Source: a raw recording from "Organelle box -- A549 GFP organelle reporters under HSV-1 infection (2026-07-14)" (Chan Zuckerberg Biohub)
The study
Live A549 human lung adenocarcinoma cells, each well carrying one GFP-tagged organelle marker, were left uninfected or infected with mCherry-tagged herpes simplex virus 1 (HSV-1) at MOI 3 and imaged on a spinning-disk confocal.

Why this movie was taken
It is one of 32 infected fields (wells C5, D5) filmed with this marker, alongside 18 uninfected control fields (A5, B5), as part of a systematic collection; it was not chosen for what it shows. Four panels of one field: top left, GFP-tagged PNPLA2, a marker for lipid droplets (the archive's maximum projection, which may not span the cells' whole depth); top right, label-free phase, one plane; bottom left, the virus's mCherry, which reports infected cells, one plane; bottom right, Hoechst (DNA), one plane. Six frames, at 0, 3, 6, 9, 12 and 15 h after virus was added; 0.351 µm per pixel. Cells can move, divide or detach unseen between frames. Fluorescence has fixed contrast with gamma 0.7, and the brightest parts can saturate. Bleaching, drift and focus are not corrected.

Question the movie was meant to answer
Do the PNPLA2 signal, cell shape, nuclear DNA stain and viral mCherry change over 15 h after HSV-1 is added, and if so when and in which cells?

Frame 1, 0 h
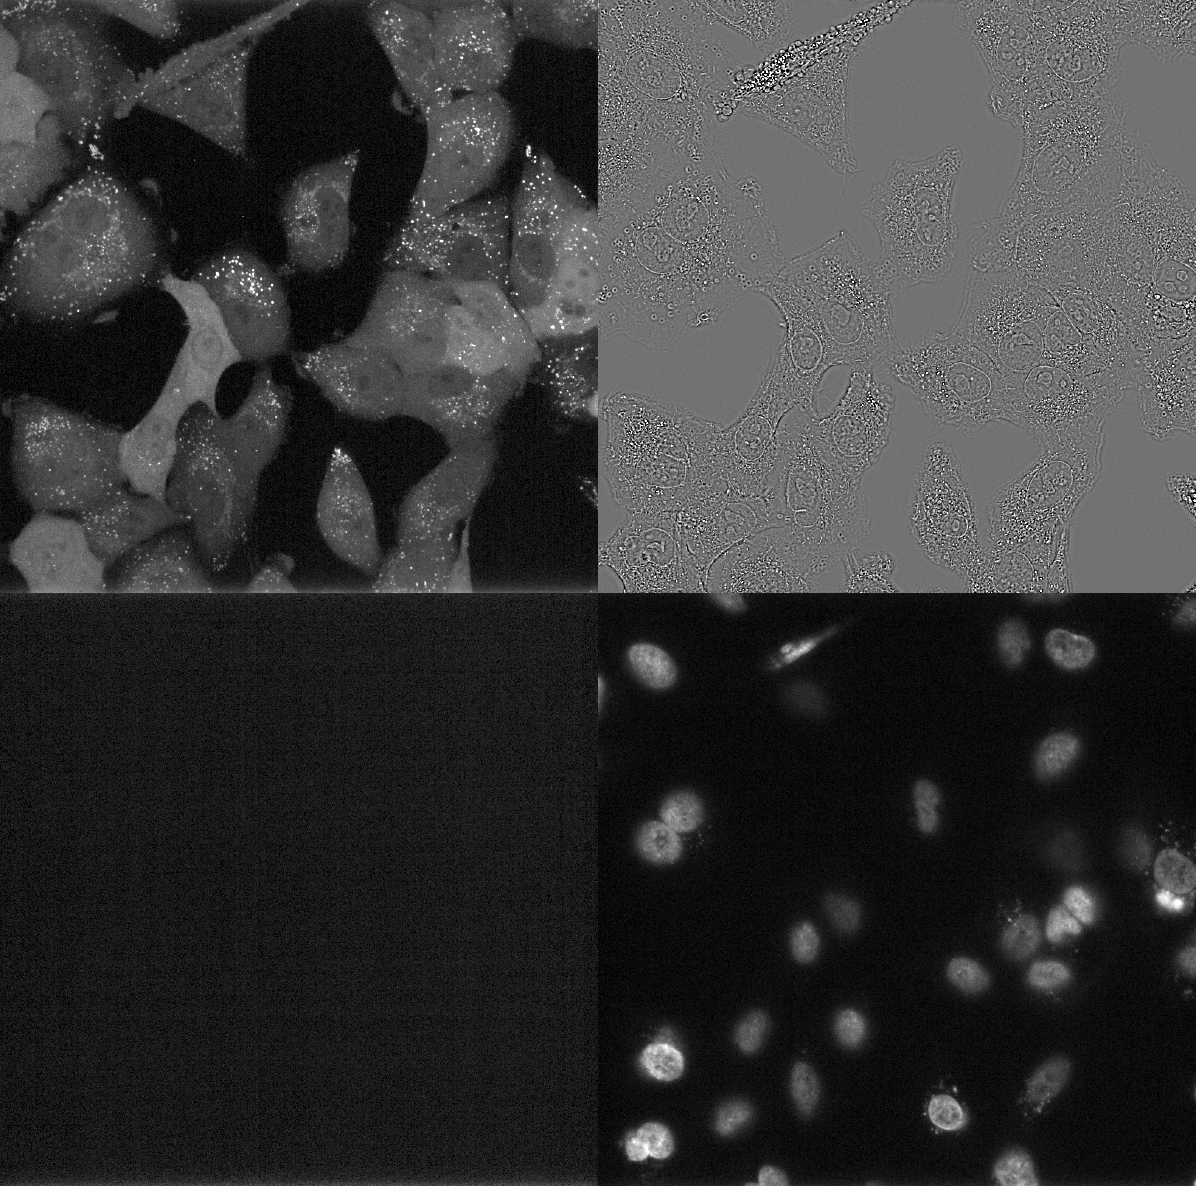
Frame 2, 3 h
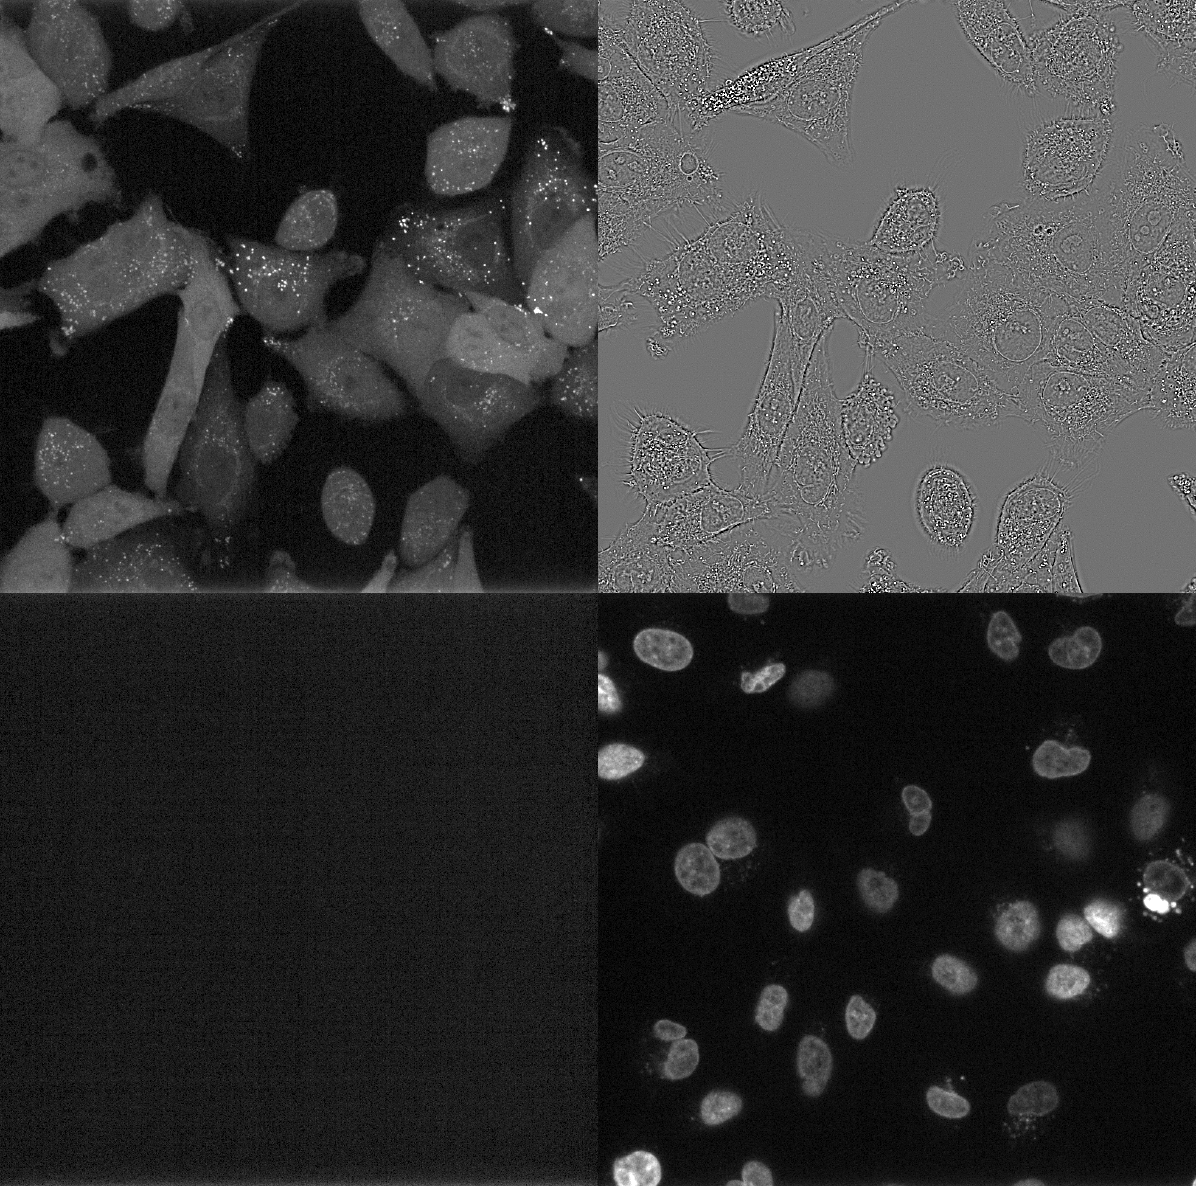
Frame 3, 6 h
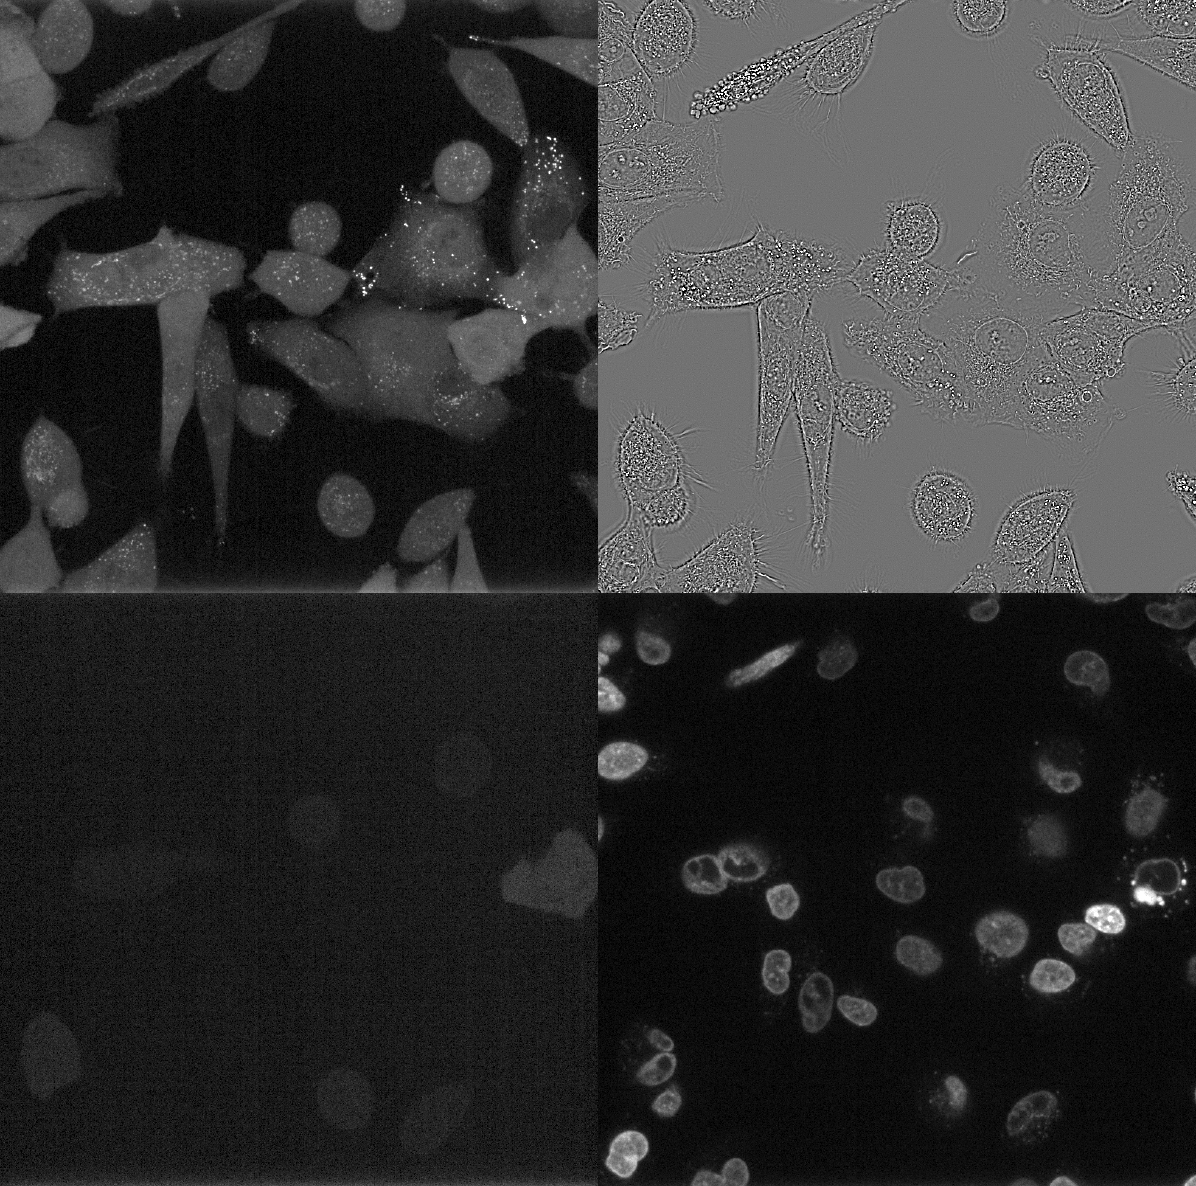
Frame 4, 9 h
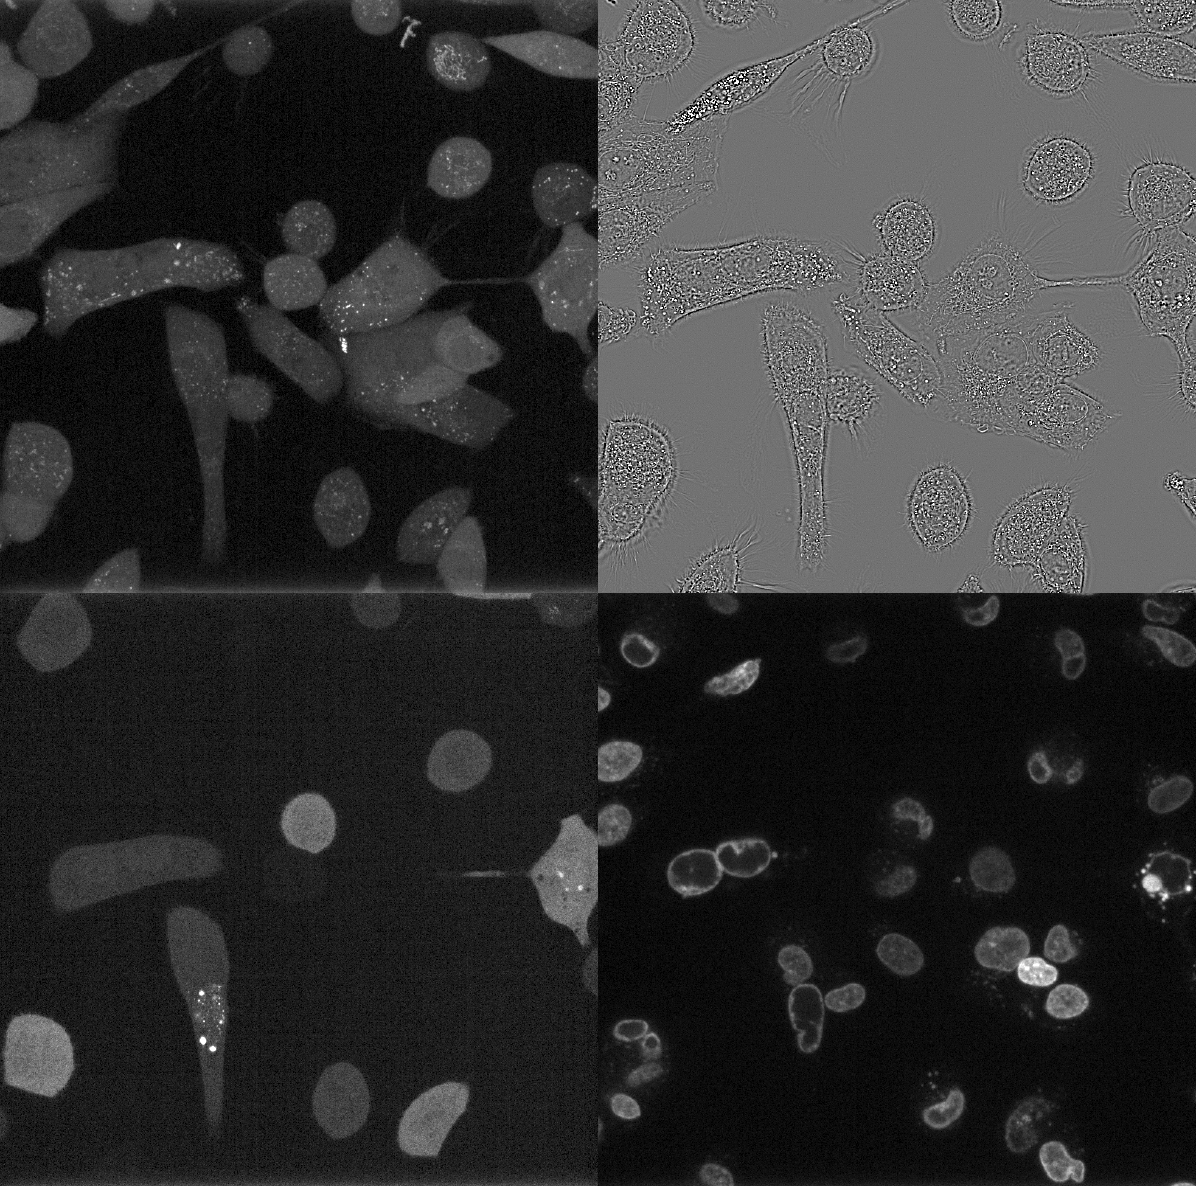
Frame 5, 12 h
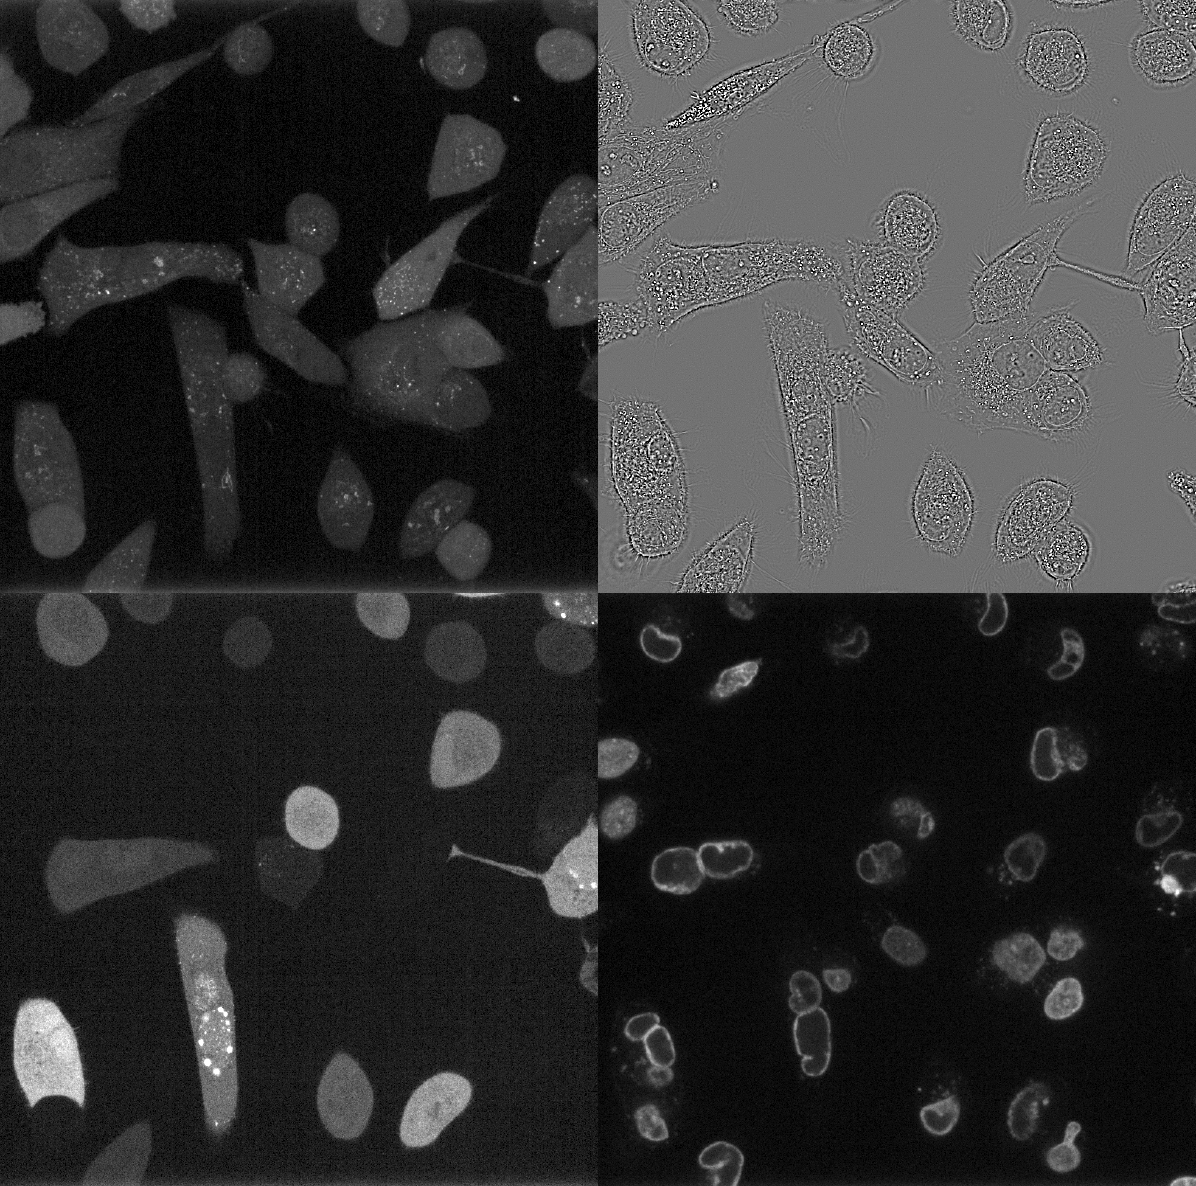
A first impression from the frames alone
Cells contract before visible viral mCherry, and several positive cells later partly re-spread. Seen: cells round or withdraw at 3 h with mCherry at background, several of them are positive by 6 h, and the central-right and right-edge cells contract before their reporter appears. By 12-15 h several positive cells are angular or elongated again. The notes' comparison shows uninfected fields spreading instead. Known: incoming tegument and immediate-early proteins can act before a late reporter is visible. Inference: an early, partly reversible loss of adhesion or rise in contractility, rather than terminal rounding. The inoculum itself could also be the trigger.

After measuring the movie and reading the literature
Virus-exposed cells shrink before their reporter glows
In all 4 virus-exposed fields examined, and neither of 2 uninfected ones, lung cancer cells covered less ground within 3 to 6 hours, mostly before the virus's red reporter could be seen, and 3 cells checked closely later spread out a little again; whether the virus itself causes this was not tested.

First, what is missing. No movie has virus-free inoculum or inactivated virus, frames are 3 h apart, and nothing reports adhesion or contractility. The one link that could be tested, whether a cell's area predicts when its reporter appears, came out null: Spearman -0.02 in 24 cells negative through 6 h. Tracking errors make that a weak null, but it does not support the proposed cause.

What is seen is a field-wide loss of footprint. All 4 exposed fields (3 independent, wells C5 and D5) shrink, by 6-14% at 3 h and 24-29% at 6 h; both controls spread. At 3 h at most 4% of cell area is mCherry-positive. Cell counts are roughly steady, so cells mostly become smaller rather than disappear.

All 5 named cells lose area in an interval that ends with mCherry near background. The former spindle goes from 727 to 419 um2 by 3 h and the central cell from 831 to 373. The central-right and right-edge cells contract later; the latter is clipped by the frame, and early outlines of both are unreliable. Among automatic tracks still negative at 6 h, only 13 of 24 shrank by over 10% from 3 to 6 h, not significant as a group. One cell in D5 was already faintly positive when first seen smaller.

Re-spreading is real in a few cells. By fixed threshold 4 of 8 hand-tracked positive cells in main end at least 20% above their minimum, one of them clipped; three do not. Three cells, A and B here and Q1 in D5, were retested with outlines relative to their own brightness, and all grew in both the GFP projection and single-plane mCherry; a persistently round cell did not. The spindle cell ends at about 60% of its starting area.

A viral cause is likeliest but only moderately so. Against it, 4 of 8 never-positive tracks lost over half their area, one spindle cell contracted with no mCherry, and C5_6 shrank as much as main with half the positive share. Handling or bystander effects fit those facts. The projection may miss thin edges, and focus and field shifts were not corrected, but controls were imaged the same way and expanded.

HSV-1 rounding is classical, and pUL7-pUL51 is known to oppose it. Live shrink-and-recover cycles are published for vaccinia; HSV-1 in that study was sampled from 8 h. Cell size was uncorrelated with HSV-1 expression elsewhere. What may be new is partial re-spreading in 3 HSV-1-positive cells; my search was short and limited to open papers.

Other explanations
1) Inoculum, medium change or other well handling (about 25%). For: area falls in the first interval in every exposed field; N2 in main goes from about 1060 to 422 um2 with mCh -2; C5_6 shrinks as much with fewer positive cells. Against: shrinkage continues to 15 h. Control handling is not described, so not excluded.
2) Bystander response to infected neighbours (about 15%). For: contracted negative cells. Against: the start precedes most reporter expression.
3) Imaging or analysis effect on the early footprint (about 5%). The maximum projection may not span the cells' depth, so thin edges may be lost; focus changes from 0 to 3 h in main (Hoechst sharpness 5.5->8.2), and field shift was not measured. Against: controls share the projection and expand, and dim as much; D5_14 sharpness changes the other way.
4) Bleaching or brightness producing re-spread: rejected for A, B and Q1 by relative outlines in both the GFP projection and the single-plane mCherry.
5) Cell swap or fusion posing as re-spread: unlikely for isolated A, B, Q1; possible elsewhere (two spindle cells in main appear to become one two-nucleus cell by 9 h, by eye only).
6) Swelling or flattening of sick cells rather than renewed adhesion: not excluded; no height or adhesion measurement.
7) Mitotic rounding: unlikely for A, B, C, which stay round or compact for 6 h or more without dividing.

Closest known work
Nearest: PMC5215335 (opened, passages): HSV-1 pUL7-pUL51 stabilises focal adhesions; cells infected with virus lacking it are smaller and round faster. Same: HSV-1 rounding and a viral factor opposing it. Differs: mutants, mainly fixed cells, no re-spread or reporter timing in the passages read.
PMC6249643 (opened, passages): live holo-tomography. HSV-1-GFP in HeLa (MOI 10) shows cytopathic effect from 8-10 h, sampled at 0 h and then from 8 h; the shrink-and-recover cycles are for vaccinia.
PMC10317221 (opened, passages): rounding is classical HSV-1 cytopathic effect, lost in a VP22-null virus. Differs: later times, fibroblasts.
PMC10374626 (opened, passages): single-cell HSV-1 imaging including A549; cell size does not correlate with viral gene expression.
PMC7948757 (opened, passages): live staged reporter; infection-induced rounding mentioned in passing.
PMC5850386 (opened): only reference entries returned, including KSHV thymidine kinase and Rho-mediated contraction.
PMC3185701 (not opened, abstract only): review of herpesviruses and Rho GTPases.
Left as possibly new: partial re-spreading of HSV-1-positive cells, 3 closely checked cells.

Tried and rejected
Automatic tracking: linking and over-splitting errors (one area ratio of 4.45), so its re-spread count (11 of 18 positive cells at least 20% above minimum) is not used, and its onset tests are only weak nulls. No per-cell tracking was run in controls. Manual-seed outlines leaked for P1, P2, N1, Q3 at 15 h, P3 at 9 h and Q2 late; N1, a small round never-positive cell, is by eye only. The 30% relative outline leaked for B at 6 h and Q1 at 3 h. Nuclear rim/core ratio was too noisy to serve as an early infection marker. C5_6 is not an independent replicate. Phase outlines were not measured.

